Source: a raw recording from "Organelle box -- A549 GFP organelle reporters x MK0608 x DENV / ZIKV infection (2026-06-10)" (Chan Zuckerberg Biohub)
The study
Live A549 human lung adenocarcinoma cells carry one GFP organelle marker and one mCherry virus reporter. They are uninfected or infected with dengue or Zika virus, and given MK-0608, which blocks viral genome replication, or its solvent DMSO.

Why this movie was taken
It is one field of well C3, dengue virus plus DMSO (vehicle), in a collection comparing infection and drug arms. It was not chosen for what it shows; fields of one well may overlap and are not independent replicates. Top left: GFP-G3BP1, a stress granule marker. Top right: label-free phase, one plane. Bottom left: mCherry pAL40, a dengue infection sensor; from general knowledge, such sensors are anchored in the endoplasmic reticulum and move into the nucleus once cut by the viral protease. Bottom right: merge, GFP green, mCherry magenta. Four spinning-disk confocal frames, at 0, 6, 12 and 18 h after the first; filming began a few hours after virus was added, dose not given. 0.352 µm per pixel. GFP is a maximum projection that may not span the whole cell depth. Display uses fixed contrast and gamma 0.7; bright parts can saturate. Bleaching, drift and focus are uncorrected, and cells can move, divide or detach unseen between frames.

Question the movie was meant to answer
In dengue-exposed cells without the antiviral, how are G3BP1 and the sensor distributed over time, and does either change?

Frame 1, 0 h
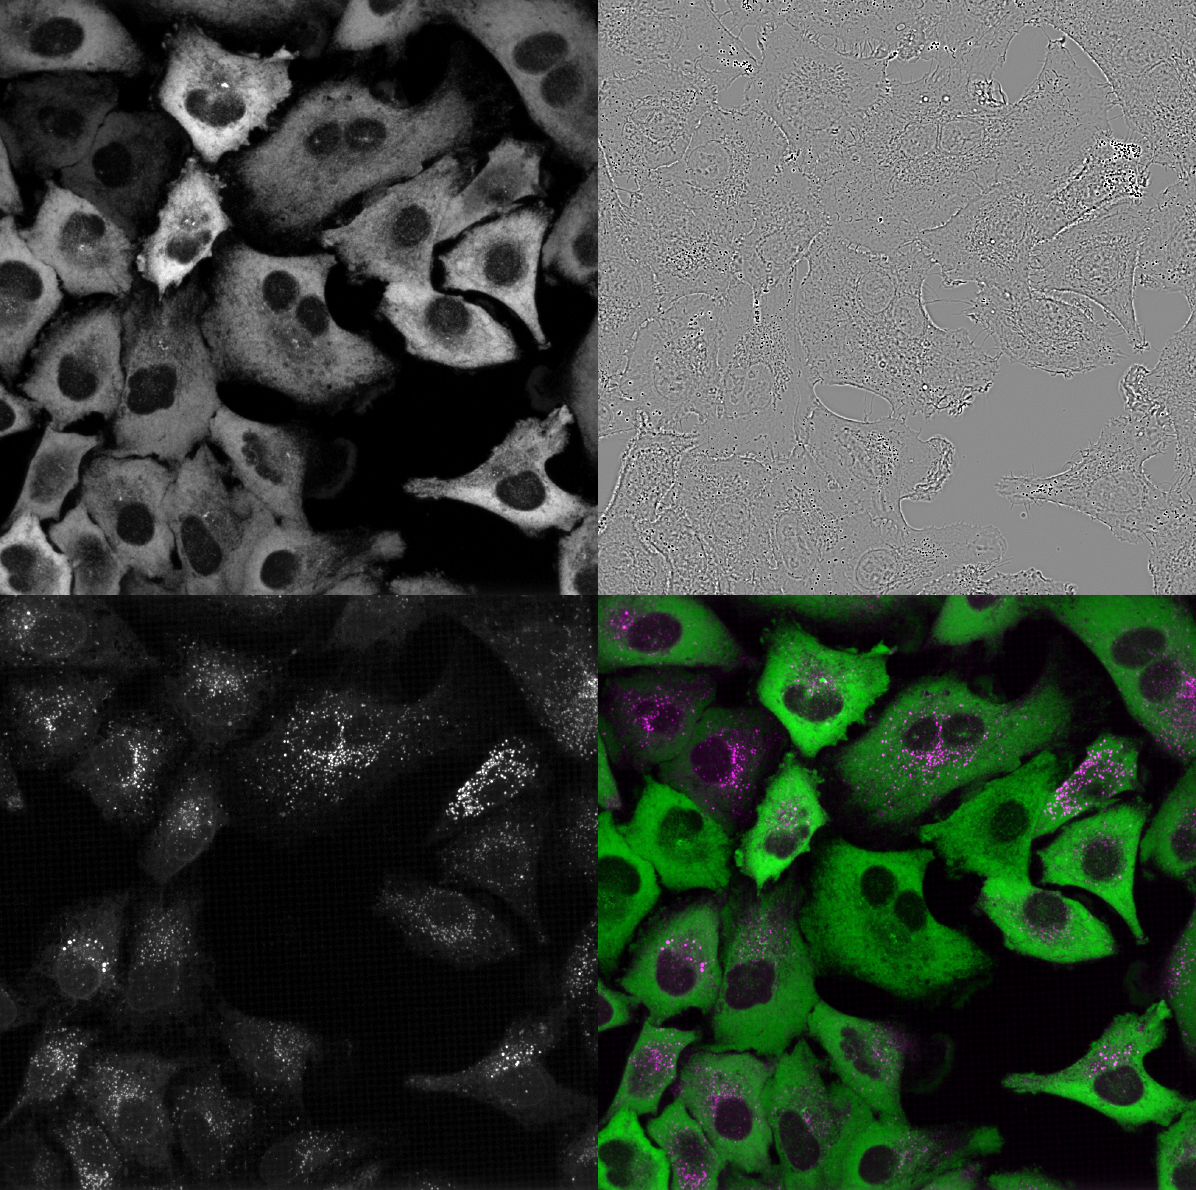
These A549 cells hold G3BP1 in reserve. It is an RNA-binding protein that normally stays dissolved in the cytosol and, when stress stalls translation and releases mRNA from ribosomes, helps condense that mRNA into stress granules. Dengue complicates this: its RNA is translated and copied at ER membranes, and in other work flaviviruses often restrain stress granule assembly. The sensor asks a separate question, whether the viral protease NS2B-NS3 is active, since cutting should free mCherry from the ER to enter the nucleus. With only DMSO present, replication is not blocked by drug.

At this point the cells look unstressed and show no clear protease activity. G3BP1 fills the cytoplasm smoothly and is excluded from nuclei; the few small bright spots beside nuclei in one or two cells are too sparse to indicate a granule response. The sensor forms puncta clustered near nuclei over a faint cytoplasmic haze, and no nucleus stands out as mCherry-filled. Those puncta are probably sensor or its mCherry remnant in lysosomes, or aggregates, rather than plain ER. Several cells, including a large binucleate one, have almost no sensor, so they could not report infection. The cells are flat and spread, with open gaps between them; which are infected cannot yet be told.

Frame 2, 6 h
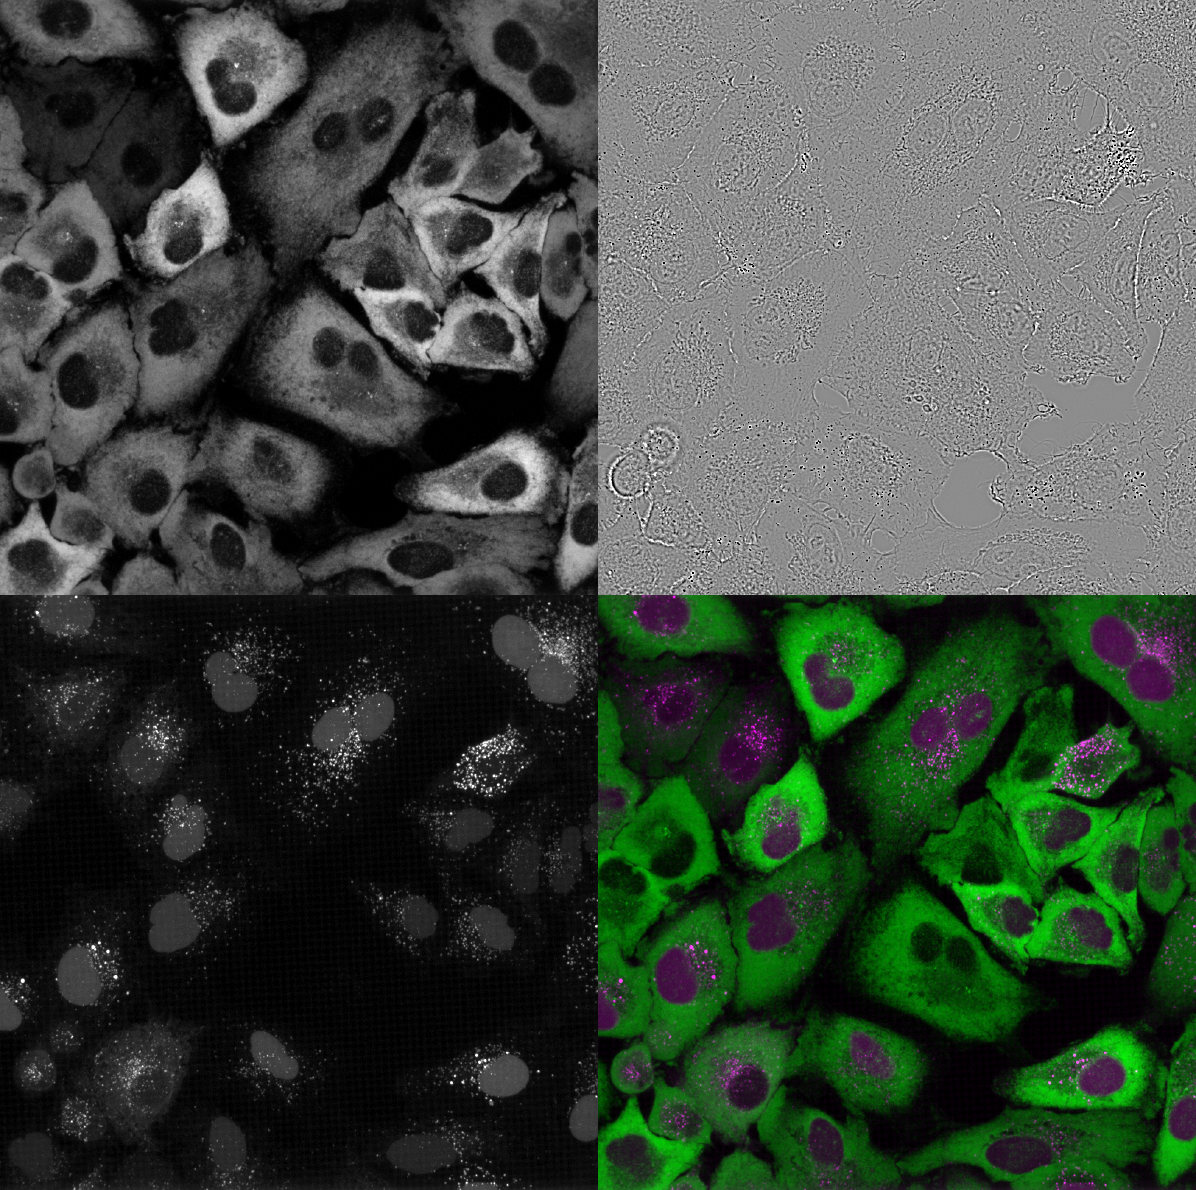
Dengue protease has probably become active in most sensor-bearing cells. mCherry now fills their nuclei, including both nuclei of the large binucleate cells that carry sensor, while the cytoplasmic haze has faded to less than half. That reciprocal shift fits NS2B-NS3 cutting the ER-anchored sensor once viral polyprotein is being made. Uninfected fields filmed alike keep unfilled nuclei, so the shift needs virus; infected fields given MK-0608 have fewer filled nuclei at this time, so genome replication probably speeds it, though each arm is a single well. So many cells switching within one six-hour window suggests infection by the initial inoculum rather than spread between neighbours. The perinuclear puncta persist, and uninfected cells carry them too, supporting the idea that they are a separate, uncleavable pool. A lower-left cell keeps its haze and a dark nucleus, so it is uninfected or lagging; the sensor-poor binucleate cell remains uninformative.

G3BP1 stays smooth and cytoplasmic even in nucleus-positive cells, so protease activity has not brought a visible stress granule response. Either translation stress is mild, or the virus restrains assembly; transient granules could also have been missed. Smaller cells now crowd the right-hand cluster, probably after division or migration, and two cells have rounded at lower left, either dividing or dying.

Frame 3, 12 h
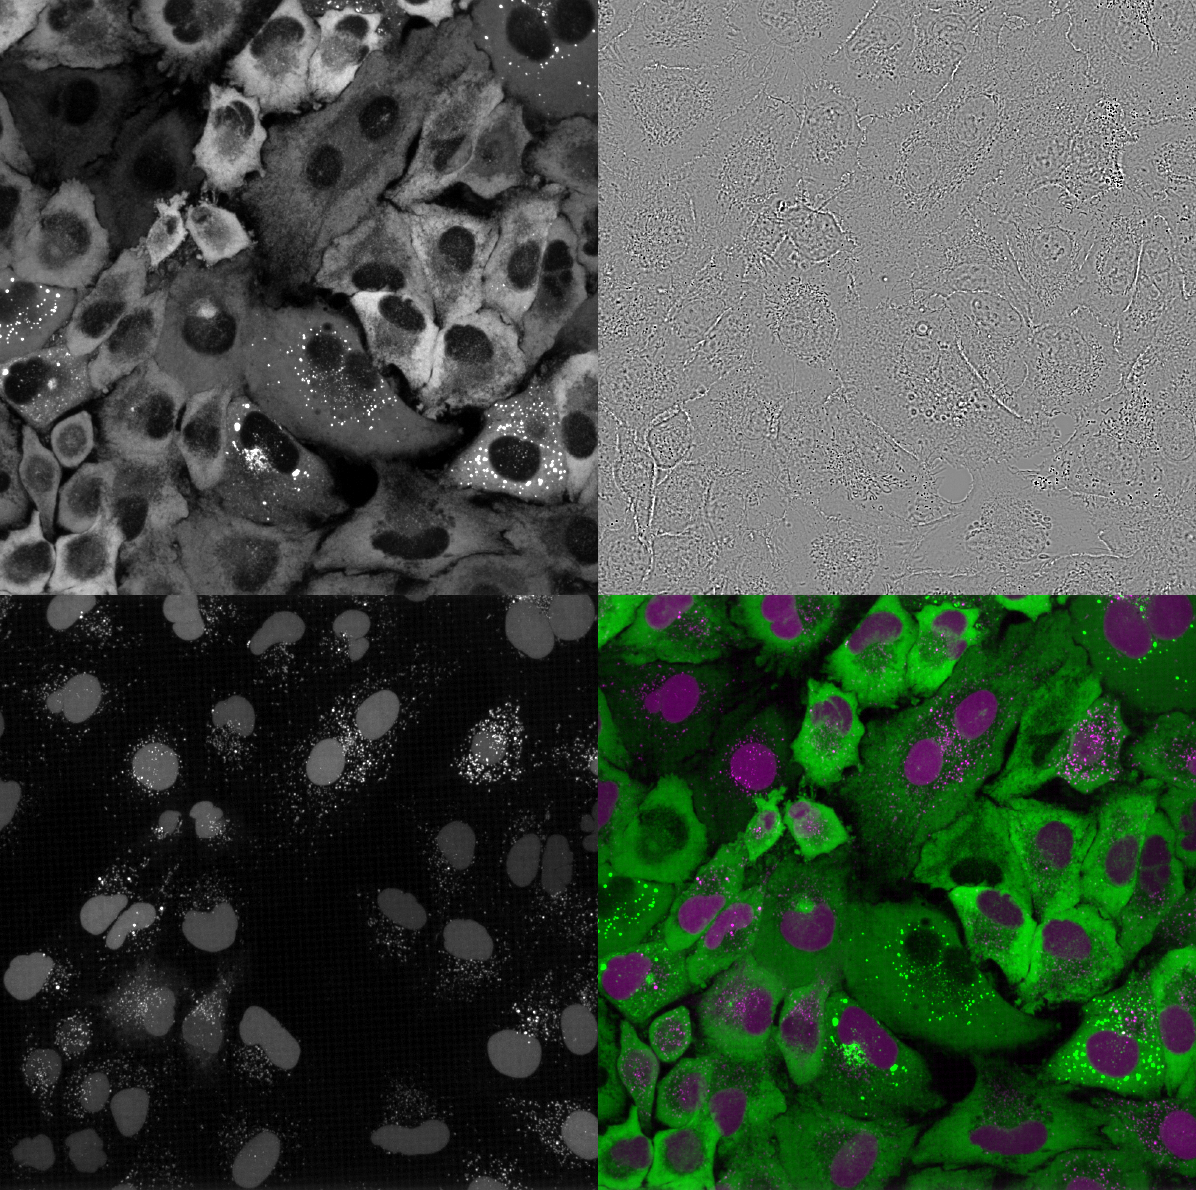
Infected cells have begun to condense G3BP1, but only some of them. About six cells now carry bright cytoplasmic foci, among them the upper-right binucleate cell and the lower-right cell, which were nearly smooth at 6 h although their nuclei already held mCherry. Diffuse G3BP1 has dimmed in several, but it has also dimmed in smooth neighbours, so dimming alone does not show recruitment from the soluble pool. Viral double-stranded RNA is the likely trigger, by either of two routes known in A549 cells: dengue activates PKR, which phosphorylates eIF2α and can build stress granules (PMC10653888), and it also activates RNase L (PMC8177694), which in response to double-stranded RNA yields small round G3BP1 bodies instead of stress granules (PMC7008361). G3BP1 alone cannot separate them.

Nuclear mCherry has strengthened in many cells and reached most laggards, including the upper-left cells, so cleavage appears to continue; in the upper-right and lower-right cells its brightness has merely held. The elongated binucleate cell has bright nuclei and smooth G3BP1: protease activity is not sufficient for granules. The sensor-poor binucleate cell also has foci, suggesting infection its reporter cannot show. Any viral restraint is therefore incomplete. Small spread cells where two had rounded at lower left favour division over death.

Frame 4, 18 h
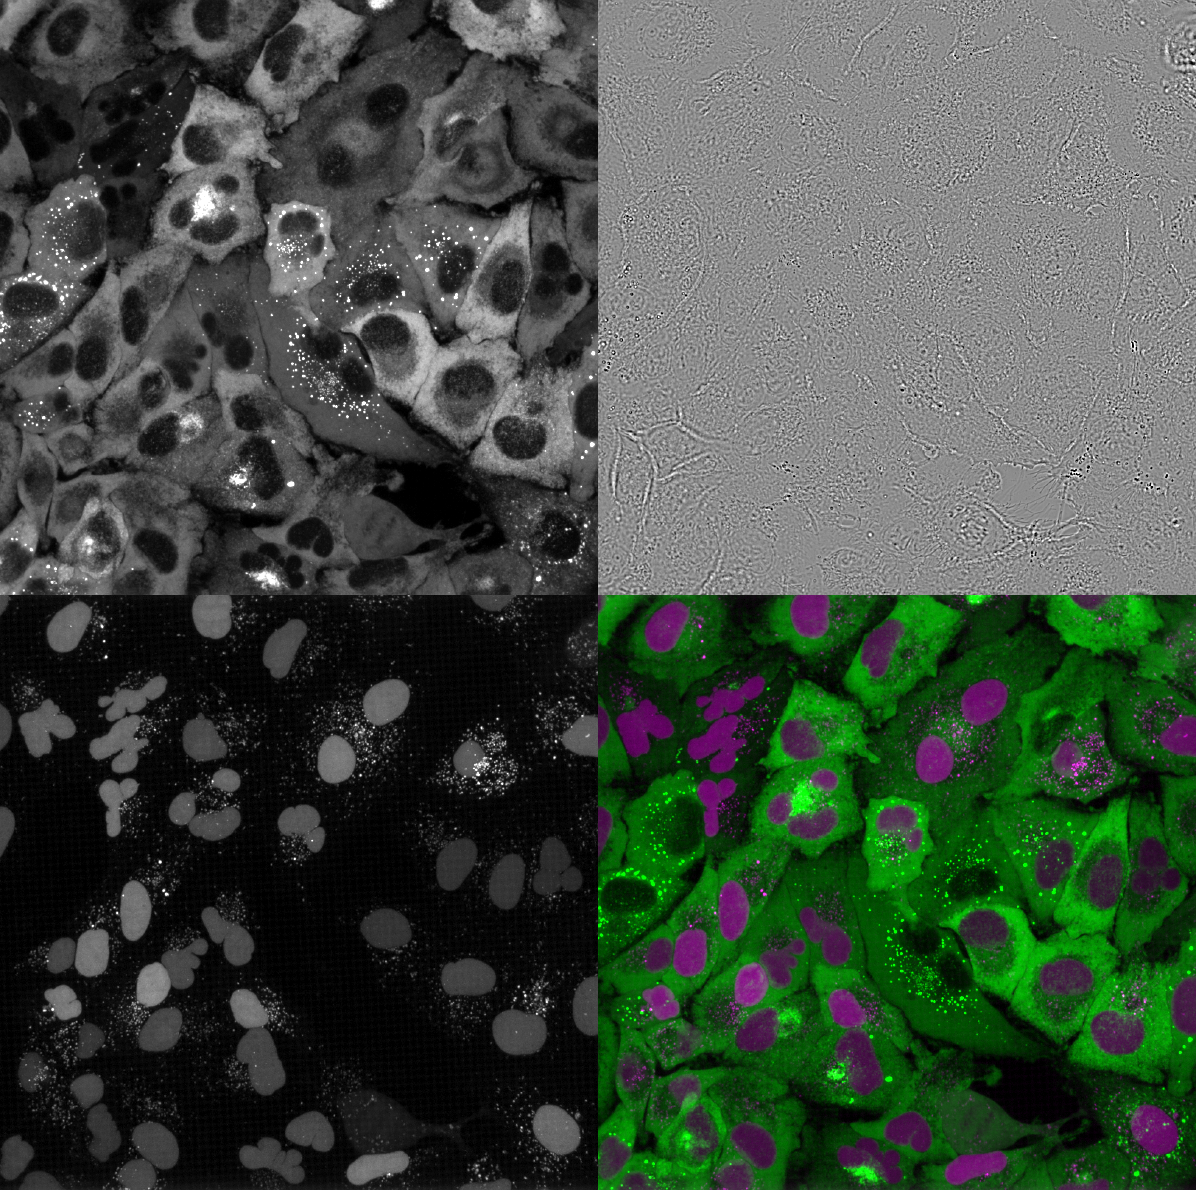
G3BP1 condensation has spread to more cells, but it looks reversible. At least four cells that were smooth at 12 h now hold scattered foci, including two near-sensorless ones, so sensor cleavage cannot reveal every responder. The lower-right cell full of granules at 12 h, matched by its nucleus and nearby sensor puncta, is nearly smooth, with diffuse G3BP1 no dimmer than before. This suggests disassembly; sporadically oscillating stress granules have been reported in dengue-infected hepatoma cells (PMC5225315). Several other cells carry compact clumps beside or between nuclei, perhaps granules gathered along microtubules, or a different kind of G3BP1 deposit.

The elongated binucleate cell stays mCherry-positive and granule-free, so protease activity and condensation remain uncoupled. mCherry outlines many lobed or multiple nuclei, notably upper left, where they were round or nearly so; their cells remain spread, so faulty mitosis is likelier than apoptosis. Uninfected fields also contain lobed and multiple nuclei, so infection need not be the cause. One tapering cell near the lower gap is probably in anaphase: G3BP1 and mCherry spread throughout it because the nuclear envelope has broken down, and two parallel bands about 7 µm apart exclude G3BP1, as separating chromosome sets would. Cells with filled nuclei can therefore probably still enter division.

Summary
These A549 cells carry two readouts of dengue infection. The sensor probably sits in the ER until viral NS2B-NS3 cuts it and frees mCherry to enter the nucleus; G3BP1 stays dissolved in cytosol until stalled translation or RNA decay makes it condense with RNA. At 0 h the cells appeared quiet: G3BP1 was mostly smooth, and the sensor formed perinuclear puncta over a faint haze, with no filled nuclei. By 6 h mCherry filled most sensor-bearing nuclei as haze faded, while G3BP1 remained largely smooth. By 12 h most laggards had switched, and about six cells had condensed G3BP1 into bright foci. By 18 h foci or compact clumps occupied more cells, yet one granule-filled cell appeared to have cleared; many nuclei were lobed or multiple, and one cell was probably in anaphase. In sensor-bearing cells, protease activity therefore probably came first and condensation followed in only a subset, perhaps through PKR or RNase L sensing viral RNA.

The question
Both change. The sensor moves from puncta plus cytoplasmic haze (0 h) to nuclei (6 h), strengthening and spreading through 12 and 18 h, while the puncta persist. G3BP1 is diffuse and cytoplasmic at 0 and 6 h, then forms foci in some cells at 12 h and more at 18 h; many nucleus-positive cells stay smooth. Other arms of the experiment support a viral cause. Two uninfected DMSO fields show neither change through 18 h, apart from one cell with perinuclear foci at 0 h. Two dengue fields with MK-0608 fill their nuclei later, mostly between 12 and 18 h, and few of their cells hold foci. Replication thus appears to speed cleavage and promote condensation, though each arm is one well and one drug-treated cell had foci at 0 h. Six-hour gaps hide short-lived granules, G3BP1 alone cannot identify stress granules, and sensor-poor cells cannot report infection.

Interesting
1. Sensor-poor cells condense G3BP1 readily: at 18 h four of five evident ones hold scattered foci (the fifth has one bright streak), against a minority of sensor-bearing cells. Sensor expression might alter infection or innate sensing, although a similar ER-anchored reporter did not reduce dengue production (PMC9640912); chance or shared ancestry may explain it (low confidence, few cells). Test: stain NS3 and double-stranded RNA, and compare sensor-free and uncleavable-sensor lines.

2. Foci persist at 12 and 18 h in the sensor-poor binucleate cell but seem to vanish in the lower-right cell. Cells may differ in dephosphorylating eIF2α, or the persistent foci may be RNase L-dependent bodies (moderate for the difference, low for mechanism). Test: image every few minutes in PKR or RNase L knockouts; stain TIA1 and PABP.

3. G3BP1 clumps sit in nuclear indentations or between lobes, with an early patch at 12 h; a second dengue field of this well shows the same at 18 h. Lobed nuclei also occur in uninfected fields, without such large clumps, so the clumps may collect in existing indentations, perhaps at the centrosome, rather than deform nuclei; viral replication membranes gathering there are an alternative (moderate for placement, low for cause). Test: stain double-stranded RNA, pericentrin and lamin, and track mitoses with uninfected controls.

